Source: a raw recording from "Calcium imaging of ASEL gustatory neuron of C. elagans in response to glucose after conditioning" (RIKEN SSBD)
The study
Adult C. elegans with the FRET calcium indicator YC2.60 in the taste neuron ASEL were fed overnight on NaCl-free plates with 100 mM glucose (conditioned) or without (naive), then imaged in a microfluidic device while glucose at the nose was stepped. The collection compares naive wild type (control), conditioned wild type and conditioned unc-13(e51), a mutant defective in synaptic transmission.

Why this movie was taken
It is one of several recordings of conditioned wild-type worms, and was not chosen for what it shows. Same field in three panels: CFP (left), YFP (middle; shared grey scale), YFP/CFP ratio (right; blue 1.7 or less, lower calcium, to red 4.7 or more, higher calcium; brightness follows total fluorescence). 241 frames, 0 to about 131 s, about 0.546 s apart; 0.4 µm per pixel. Glucose starts at 15 mM, drops to 0 mM at about frame 101 (55 s) and returns to 15 mM at about frame 201 (109 s); switch frames are inferred. Images are aligned, background-subtracted and smoothed, without motion, bleaching or bleed-through correction. Movement and focus change brightness; colour at dim edges or in autofluorescent tissue is not a calcium readout.

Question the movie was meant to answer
Does calcium in ASEL of a glucose-conditioned wild-type worm change when glucose at the nose is stepped down or up, and if so when and in which direction?

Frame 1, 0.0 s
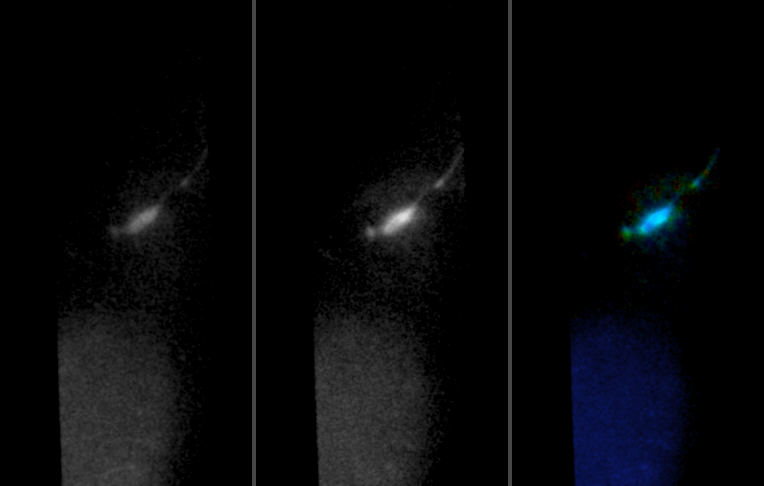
The neuron in view is ASEL, the left member of the ASE taste pair in the worm's head. Its cell body sits at the centre of the signal, and a thin beaded process, most likely the dendrite, runs toward the nose, where its ciliated ending samples the outside fluid. A small bright spot at the opposite pole may be the start of the axon.

In other work, ASEL is an ON cell for salt: rising NaCl acts through receptor guanylyl cyclases, cGMP and TAX-2/TAX-4 channels, depolarizing the cell and letting calcium in, which drives transmitter release. How it senses glucose is less clear. It could respond directly, to osmolarity, or through input from other neurons, the last being what the unc-13 worms test. Here, a worm kept overnight on glucose without salt will lose and then regain 15 mM glucose.

For now ASEL has 15 mM at its nose and appears to be at low to moderate calcium: YFP already outshines CFP in the cell body, but the ratio is in the lower part of its range. One frame cannot show whether this level is stable. The apparent differences in the thin process and polar spot are too dim to trust, and the broad low-ratio area is probably autofluorescence, not ASEL.

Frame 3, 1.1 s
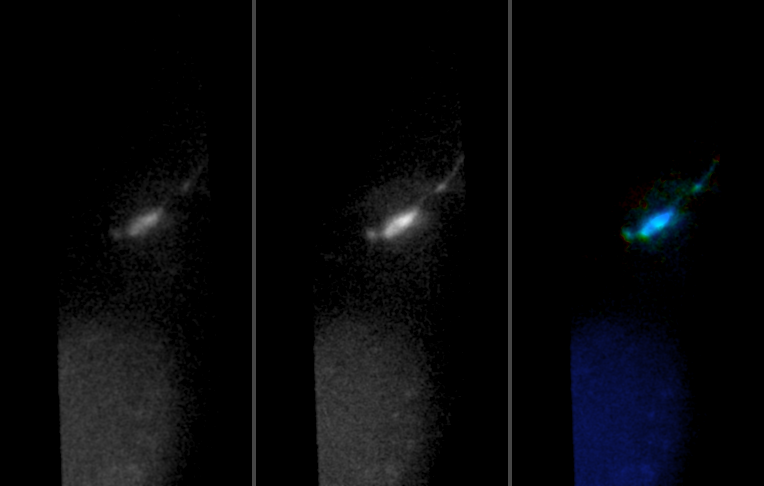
ASEL stays in its resting range, with no calcium event over this first second while glucose at the nose remains at 15 mM. The ratio in the middle of the cell body is perhaps slightly lower than at the start, but CFP and YFP keep nearly the same balance. A dip this small, across three frames, cannot be told apart from noise or from the worm's slight shift, which carries the cell body and dendrite together. The higher-ratio rim that appears at the axon-side end of the cell body is probably a mismatch between the channels at a moving edge, not local calcium entry.

A steady level is plausible here: with no known change in stimulus, ASEL's channels and calcium pumps could simply be in balance. One second is too short to rule out slow drift or spontaneous fluctuations, so the baseline needs the rest of the period before the glucose drop.

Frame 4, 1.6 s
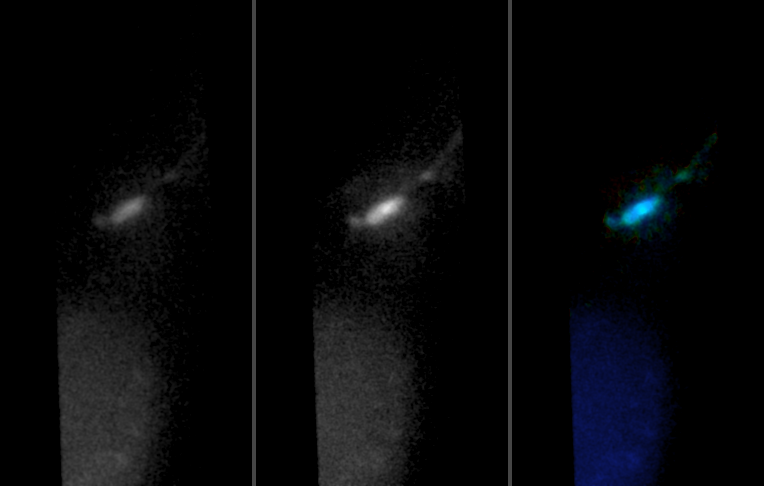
ASEL is still at its low-to-moderate resting calcium, with glucose unchanged at 15 mM; what changed is the worm's position. The cell body, dendrite and neighbouring autofluorescent tissue shift together, mostly sideways to the dendrite's axis, so the head as a whole has moved, probably through contraction of body-wall muscle against the channel. The dendrite also looks fainter and more blurred, which fits a change of focus or motion during exposure better than any change in the neuron.

The ratio in the middle of the cell body is marginally higher, undoing the slight dip noted at 1.1 s, so that dip now looks like baseline jitter. The high-ratio rim at the axon-side end has also gone. Its brevity argues against sustained local calcium entry, but its absence during a larger movement makes motion mismatch a less certain explanation; noise or focus could also have produced it.

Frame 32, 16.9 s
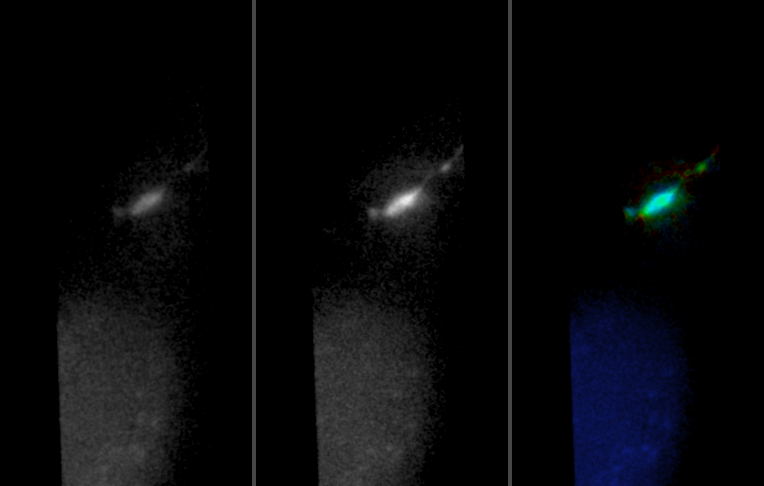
ASEL's calcium rises spontaneously while glucose at its nose is still 15 mM, so this activity is not a response to the step. After 1.6 s the cell-body ratio first edges up, from about 2.3 to 2.4-2.5 around 5 to 6.5 s, then sinks to its lowest, about 2.1, by 11.5 s. It then climbs to about 2.8 within 2 s, and by 16.9 s has slipped only to about 2.6, still well above where it began.

The rise fills the cell body. CFP dims by about a fifth while YFP stays bright, as expected when calcium raises FRET in YC2.60. The autofluorescent tissue keeps its low ratio, which argues against a general change in illumination or channel balance. Voltage-gated calcium entry is a likely source, with pumps then starting to clear it; the indicator's own calcium release may stretch the decline.

The head lurches by about 8 µm during the rise, mostly across the dendrite's axis, so a motion contribution or shared drive from the motor circuit remains possible. ASEL's baseline is therefore not flat, and any later response must stand out from such spontaneous events.

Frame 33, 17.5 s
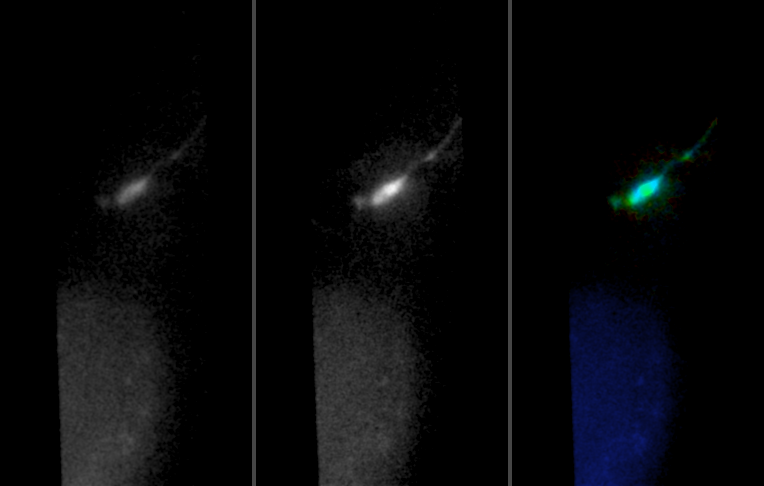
ASEL's calcium stays raised after its spontaneous rise, so the slow fall seen by 16.9 s has paused rather than continued. The ratio in the middle of the cell body is level or very slightly higher. A difference that small over one frame is within the flicker, so it is not a second event. Glucose is still 15 mM. Lingering calcium entry, or slow calcium release from YC2.60, could each hold the signal up, and the return to baseline has not yet been seen.

The clear change is another head movement, mostly sideways to the dendrite, which carries cell body, dendrite and autofluorescent tissue together, probably by muscle contraction. The central ratio barely responds, which modestly weakens motion as the cause of the earlier rise. The dendrite now shows as a more continuous process in CFP, and its bead loses some of its higher ratio. That fits a change in focus or channel overlap better than calcium leaving the dendrite.

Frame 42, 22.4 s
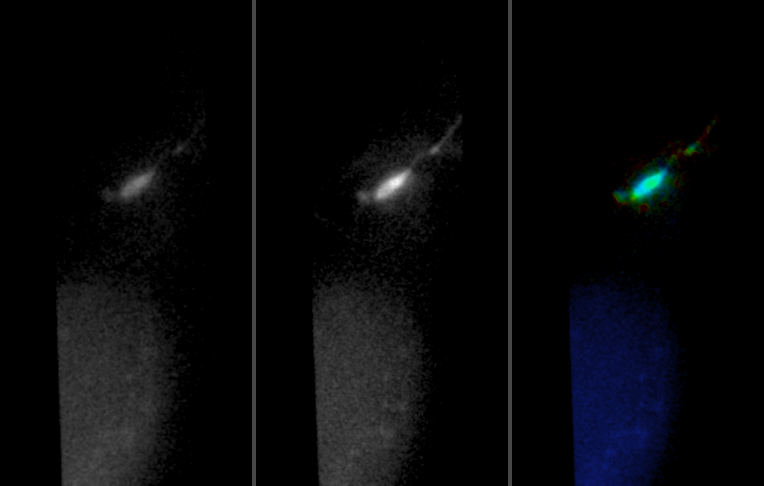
ASEL's calcium resumes a slow fall, so the pause at 17.5 s was only brief, but the spontaneous rise is far from cleared. The ratio in the middle of the cell body eases from about 2.65 to its lowest, about 2.5, around 20 to 21 s, then edges back to 2.6 by 22.4 s, an uptick too small to separate from flicker. Even at its lowest it stays above the 2.2-2.3 seen at the start and the 2.1 just before the rise, so more than half of the gain remains, with glucose still at 15 mM.

So slow a decline suggests that some calcium entry continues while pumps and stores remove calcium; the indicator's unbinding probably lengthens the tail as well. ASEL therefore holds a modestly raised level rather than firing and recovering. The autofluorescent tissue keeps its ratio and the head shifts only slightly, making illumination or movement a less likely cause.

The dendrite's higher ratio beyond its bead accompanies fading CFP there, so dim signal or focus is a likelier explanation than calcium entry near the nose.

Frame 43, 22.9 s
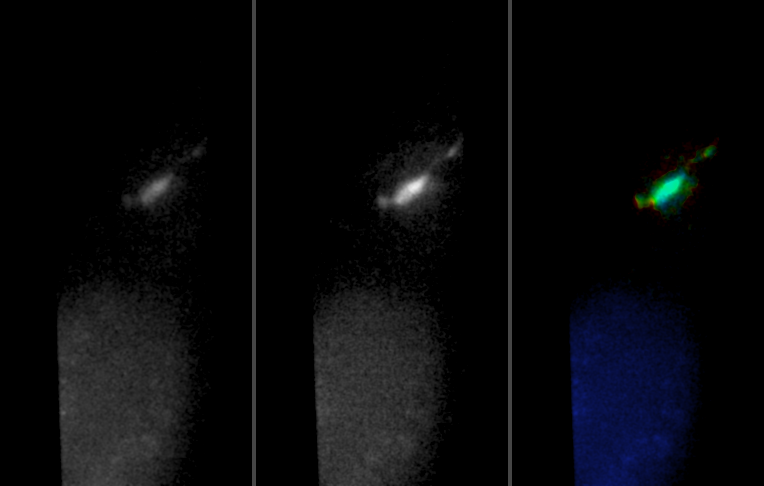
ASEL's calcium may be edging up again, since the ratio through the middle of the cell body rises modestly and fairly evenly, extending the small uptick at 22.4 s. Glucose is still 15 mM, so a real rise would be more spontaneous activity, perhaps renewed voltage-gated calcium entry before the first transient has fully cleared.

The rise coincides with a quick sideways lurch of the head, which carries the cell body, dendrite bead and autofluorescent tissue together, probably by muscle contraction. CFP and YFP both look softer, so motion or focus could have shifted the ratio. The autofluorescent tissue keeps its low ratio, which argues against a general change in channel balance but cannot exclude an effect confined to the small, bright neuron. Input linked to head movement is another possibility. Whether the ratio stays up once the head settles will help separate these.

The higher-ratio neck and polar spot on the axon side are too dim and edge-like to show local calcium entry. The dendrite beyond its bead has simply moved out of the field.

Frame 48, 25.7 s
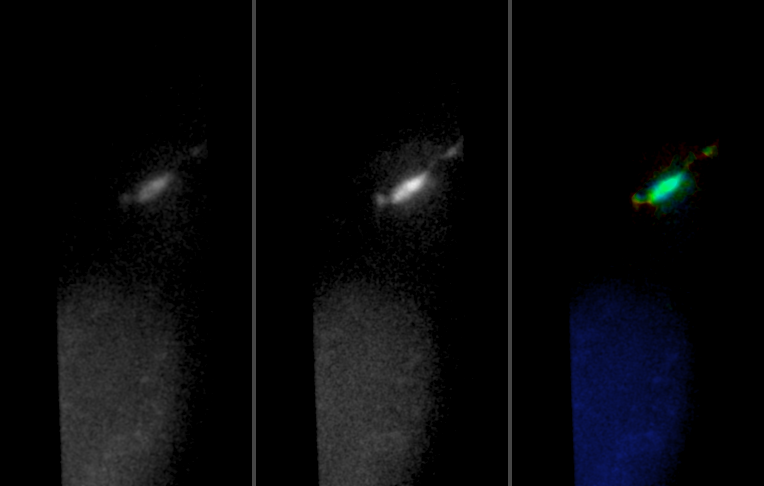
ASEL's calcium has stepped up modestly and stayed up, with glucose still 15 mM, so the rise seen at 22.9 s was more than flicker. From 22.9 to 25.7 s the cell-body ratio averages about 2.8, against about 2.6 over the 3 s before, and so matches the top of the first spontaneous rise. Within that level it peaks for a single frame at 23.5 s and dips at 24.6 s; those swings are close to the flicker and need no separate cause.

CFP is slightly dimmer than before while YFP is unchanged, as expected for more FRET. The head lurches at 22.9 s and then stays nearly still until a small shift at 25.7 s. The ratio outlasts the lurch, which weakens motion blur as the explanation, although a lasting focus change at the new position is not excluded. Renewed weak calcium entry, starting before the first rise had cleared, would account for the higher level; entry and removal are probably balanced there for now.

The axon-side neck and polar spot change ratio from frame to frame without a consistent direction, giving no sign of local calcium entry.

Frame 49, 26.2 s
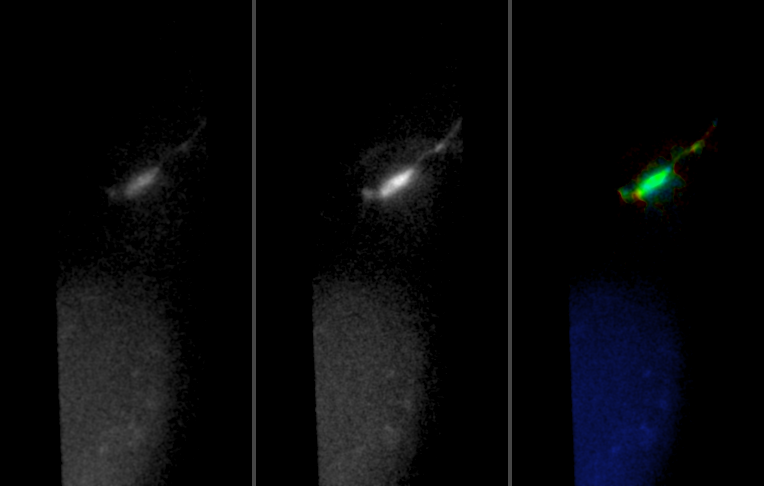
ASEL's calcium may have risen slightly further, but this is not yet an event: the ratio in the middle of the cell body goes up to about 3.0 in one frame, beyond its 25.7 s level of 2.8, with glucose still at 15 mM. A real rise would again be spontaneous, perhaps a small burst of voltage-gated calcium entry on top of the level held since 22.9 s.

The head moves at the same moment, sideways and somewhat back from the nose, carrying the cell body and autofluorescent tissue and bringing more of the dendrite into view as a thin continuous process. Body-wall muscle contraction is the probable cause. A ratio rise also accompanied the lurch at 22.9 s, in the opposite sideways direction, and outlasted it. Motion or focus is therefore a serious alternative for this single frame; input linked to head movement is a weaker guess. The autofluorescent tissue keeps its low ratio, arguing only against a general channel shift.

The high ratio along the dendrite and axon-side neck lies in dim, edge-like signal and does not show local calcium entry.

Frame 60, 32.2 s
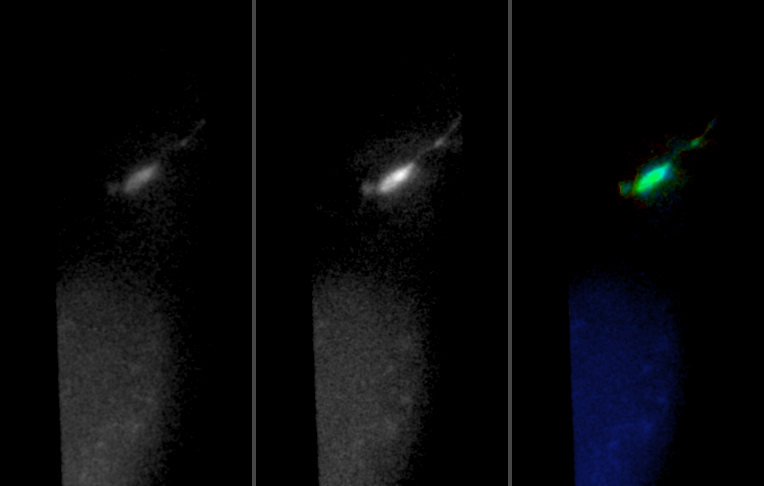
ASEL probably has a second spontaneous calcium rise, still at 15 mM glucose, on top of a first one that never cleared. The small increase at 26.2 s did not last: the ratio in the cell body falls through 27.3 s to about 2.7 at 28.4 s, so that increase was flicker or motion. The ratio then climbs within about a second to about 3.1 by 29.5 s, the highest level so far, stays near 3.0 to 3.1 through 31.1 s, and has fallen to about 2.85 by 32.2 s. The step is smaller than that of the first rise, but starts from a higher level.

Unlike the one-frame peaks at 23.5 and 26.2 s, this rise lasts about 2 s and fills most of the cell body, while the autofluorescent tissue keeps its low ratio. A short bout of voltage-gated calcium entry followed by clearance is a plausible cause. The head moves little while the ratio is up, which weakens motion as the explanation, though a focus change remains possible.

The lower ratio at the dendrite end of the cell body at 32.2 s is probably channel mismatch rather than a calcium gradient. ASEL's baseline keeps fluctuating ahead of the glucose drop.

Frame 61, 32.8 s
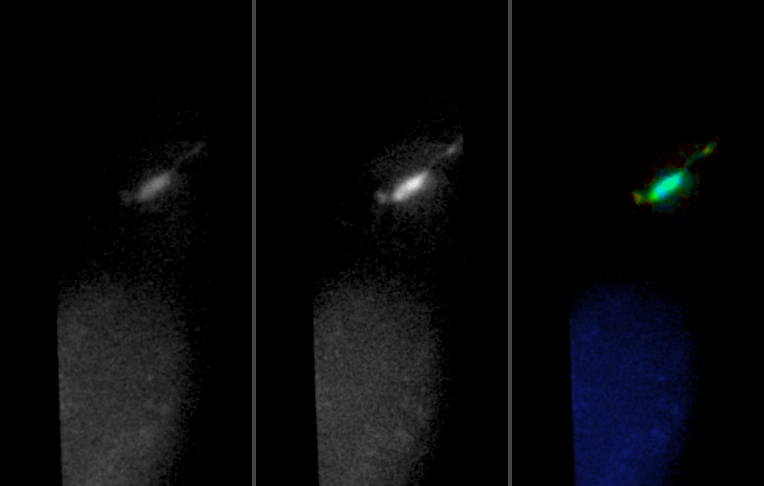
ASEL's second calcium rise is probably still subsiding: the ratio through the middle of the cell body slips a little further below its 32.2 s level, toward the low-to-moderate range, with glucose still at 15 mM. Continued pumping of calcium out of the cell or into stores would explain this. But the step is small, and CFP does not brighten as it should when FRET falls, so one frame cannot establish the decline.

The head also lurches, mostly sideways to the dendrite, and carries the cell body, dendrite and autofluorescent tissue together, probably by muscle contraction. Both channels look slightly softer, so motion or focus may account for part of the drop. Here movement accompanies a lower ratio, whereas at 22.9 and 26.2 s it accompanied a higher one, so movement has no fixed effect on the signal.

The higher ratio at the axon-side end and polar spot is probably channel mismatch or dim signal, not calcium entering the axon.

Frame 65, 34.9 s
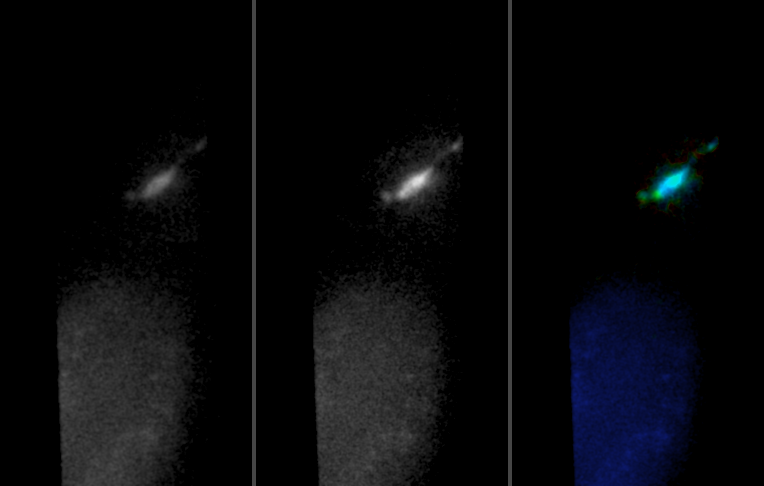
ASEL's calcium keeps falling as its second spontaneous rise ends, supporting the decline that was uncertain at 32.8 s. The ratio through the middle of the cell body dips, levels at 33.8 s, then drops to about 2.5 by 34.4 s and stays there at 34.9 s, back in the low part of its range though still slightly above where the recording began. The levelling lasts one frame, so it is flicker, not renewed entry. Glucose is still 15 mM, so this is not a response to its removal. Calcium entry has probably subsided while pumps clear the remainder, with the indicator's unbinding perhaps stretching the tail.

CFP in the cell body brightens slightly while YFP dims, the opposite changes expected when FRET falls and a better fit to falling calcium than to a change of focus. The head shifts only slightly, and the autofluorescent tissue keeps its low ratio. The dendrite bead and polar spot also lose their higher ratios. Calcium may be falling throughout the neuron, but these dim parts could equally reflect better channel overlap.

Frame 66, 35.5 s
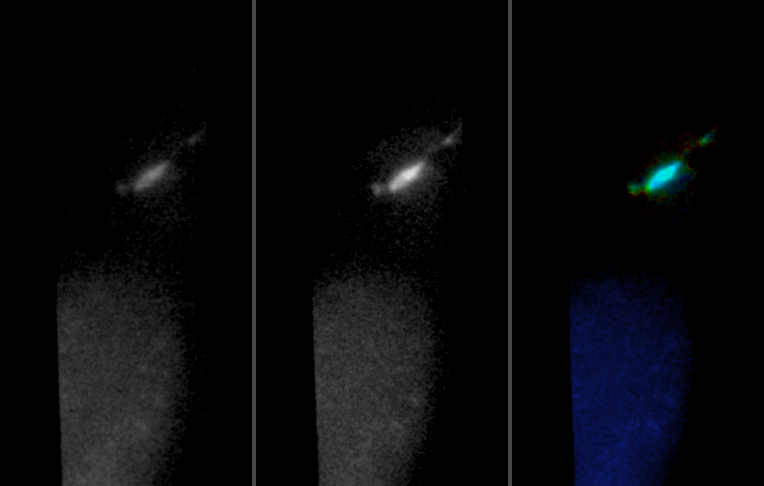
ASEL's calcium has stopped falling for now and sits in the low-to-moderate range, with no new transient and glucose still at 15 mM. The ratio through the middle of the cell body is level to marginally higher than at 34.9 s, a one-frame difference within the flicker. Calcium entry and removal may be near balance again after the second spontaneous rise, but a single frame cannot show that the decline is over.

The clear change is a head movement, mostly sideways to the dendrite, that carries the cell body, dendrite and autofluorescent tissue together, probably through muscle contraction. CFP and YFP in the cell body keep nearly the same brightness and balance across it, so the movement itself has little effect on the calcium reading here. The mixed ratios along the dendrite, polar spot and cell-body rim lie in dim, moving edges and do not show local calcium entry.

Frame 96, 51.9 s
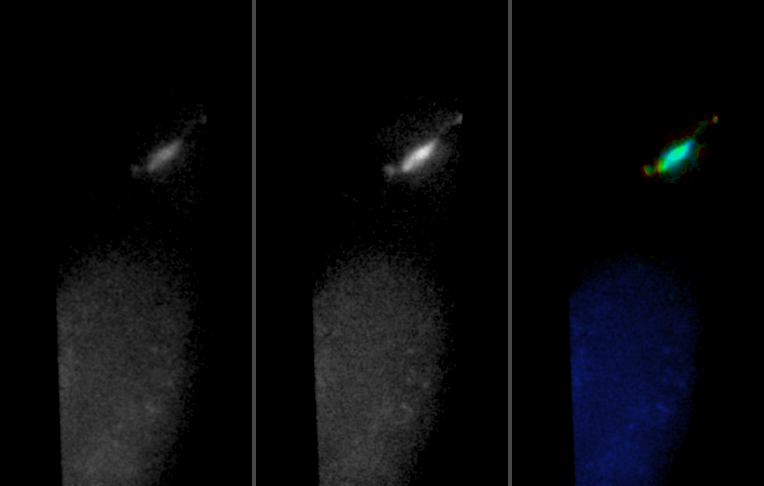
ASEL's calcium sinks further, then steps up again before 51.9 s, probably a third spontaneous event. The levelling at 35.5 s was only a pause: the cell-body ratio declines from 2.5 to about 2.2 to 2.3 around 41 to 45 s, recovers slightly by 46.4 s and is still only about 2.35 at 49.1 s. Slow clearance outpacing entry would explain the decline, with the indicator's unbinding perhaps contributing.

The ratio then climbs within about 1 s, by 50.2 s, to 2.65 across most of the cell body, and holds at 2.6 to 2.7 through 51.9 s. CFP dims slightly while YFP brightens, as expected for more FRET, and the autofluorescent tissue keeps its low ratio. The head shifts by about 3 µm as the ratio climbs and is then still while it stays up, so motion is a weaker explanation than focus or real voltage-gated entry.

This step precedes the inferred glucose drop by more than 4 s. Unless that timing is off, it cannot be a response to glucose removal, and it leaves ASEL's calcium already slightly raised as the step approaches. The still higher ratio at the axon-side end is too edge-like to show local entry.

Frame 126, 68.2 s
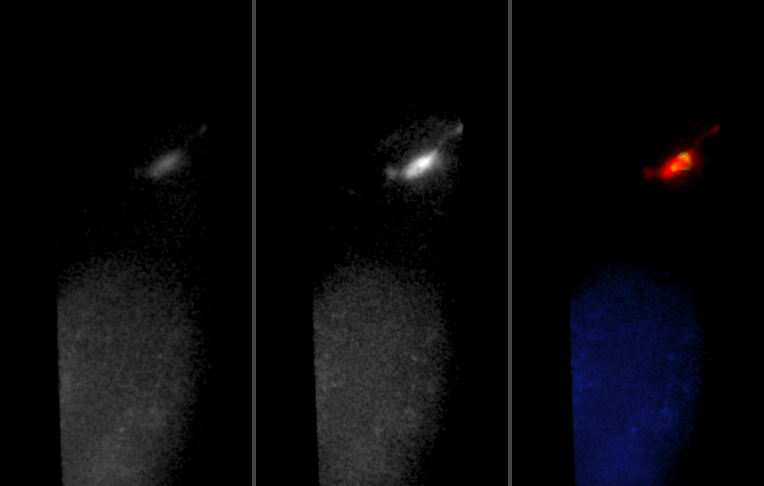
ASEL now has its strongest calcium rise so far, while its nose is in glucose-free fluid. The third rise steepens from 53.0 s and peaks at a ratio of about 3.8 at 54.6 to 55.1 s. It steepens 1 to 2 s before the inferred glucose drop, so it is spontaneous unless the switch came slightly early. The ratio then eases to about 3.1 by 61 s and holds there, above its level before the step, until 65.5 s.

It then jumps to about 4.6 in under 2 s, by 67.2 s. CFP dims by about a quarter while YFP brightens by a tenth, the autofluorescent tissue is unchanged and the head moves only about 2 µm, as expected for calcium-driven FRET rather than movement. Strong voltage-gated entry is probable; in other work the L-type channel EGL-19 carries ASEL's all-or-none depolarization to salt (PMC6401061).

The size favours a response to glucose removal. In four other wild-type worms given this protocol, one of them naive, ASEL jumps within about a second of the inferred switch. Against that, this worm's 11-12 s lag is unusual. A response built in two stages, slow fluid exchange in this trial, delayed input or another spontaneous burst all remain possible.

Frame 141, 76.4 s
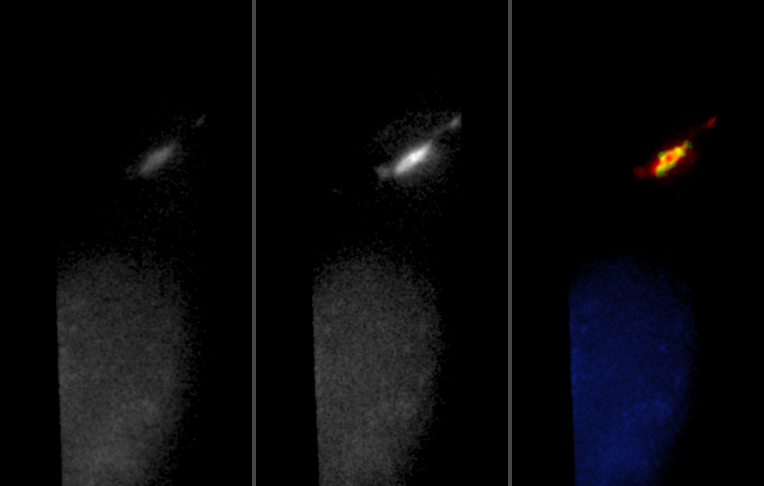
ASEL's large calcium rise passes its peak and partly declines, although glucose is still absent from its nose. The cell-body ratio stays near 4.6, close to the top of its range, through about 71 s. It then drops to about 4.1 by 73 s and holds at 4.1 to 4.2 until 75.9 s, having lost only about a fifth of its rise above the low level before the step. At 76.4 s it is marginally higher; one frame cannot show whether a new rise is starting.

Entry has probably weakened, through channel inactivation or partial repolarization, while pumps remove calcium; the indicator's unbinding may set part of the pace. CFP brightens by about a tenth while YFP barely changes, as expected for less FRET, and the autofluorescent tissue keeps its ratio. The drop also begins before the head shifts, so movement is a poor explanation.

Calcium thus relaxes from its peak to a high plateau rather than returning to baseline, so some entry must continue in glucose-free fluid. A partly adapting response to glucose removal would fit, and a long spontaneous burst is not excluded.

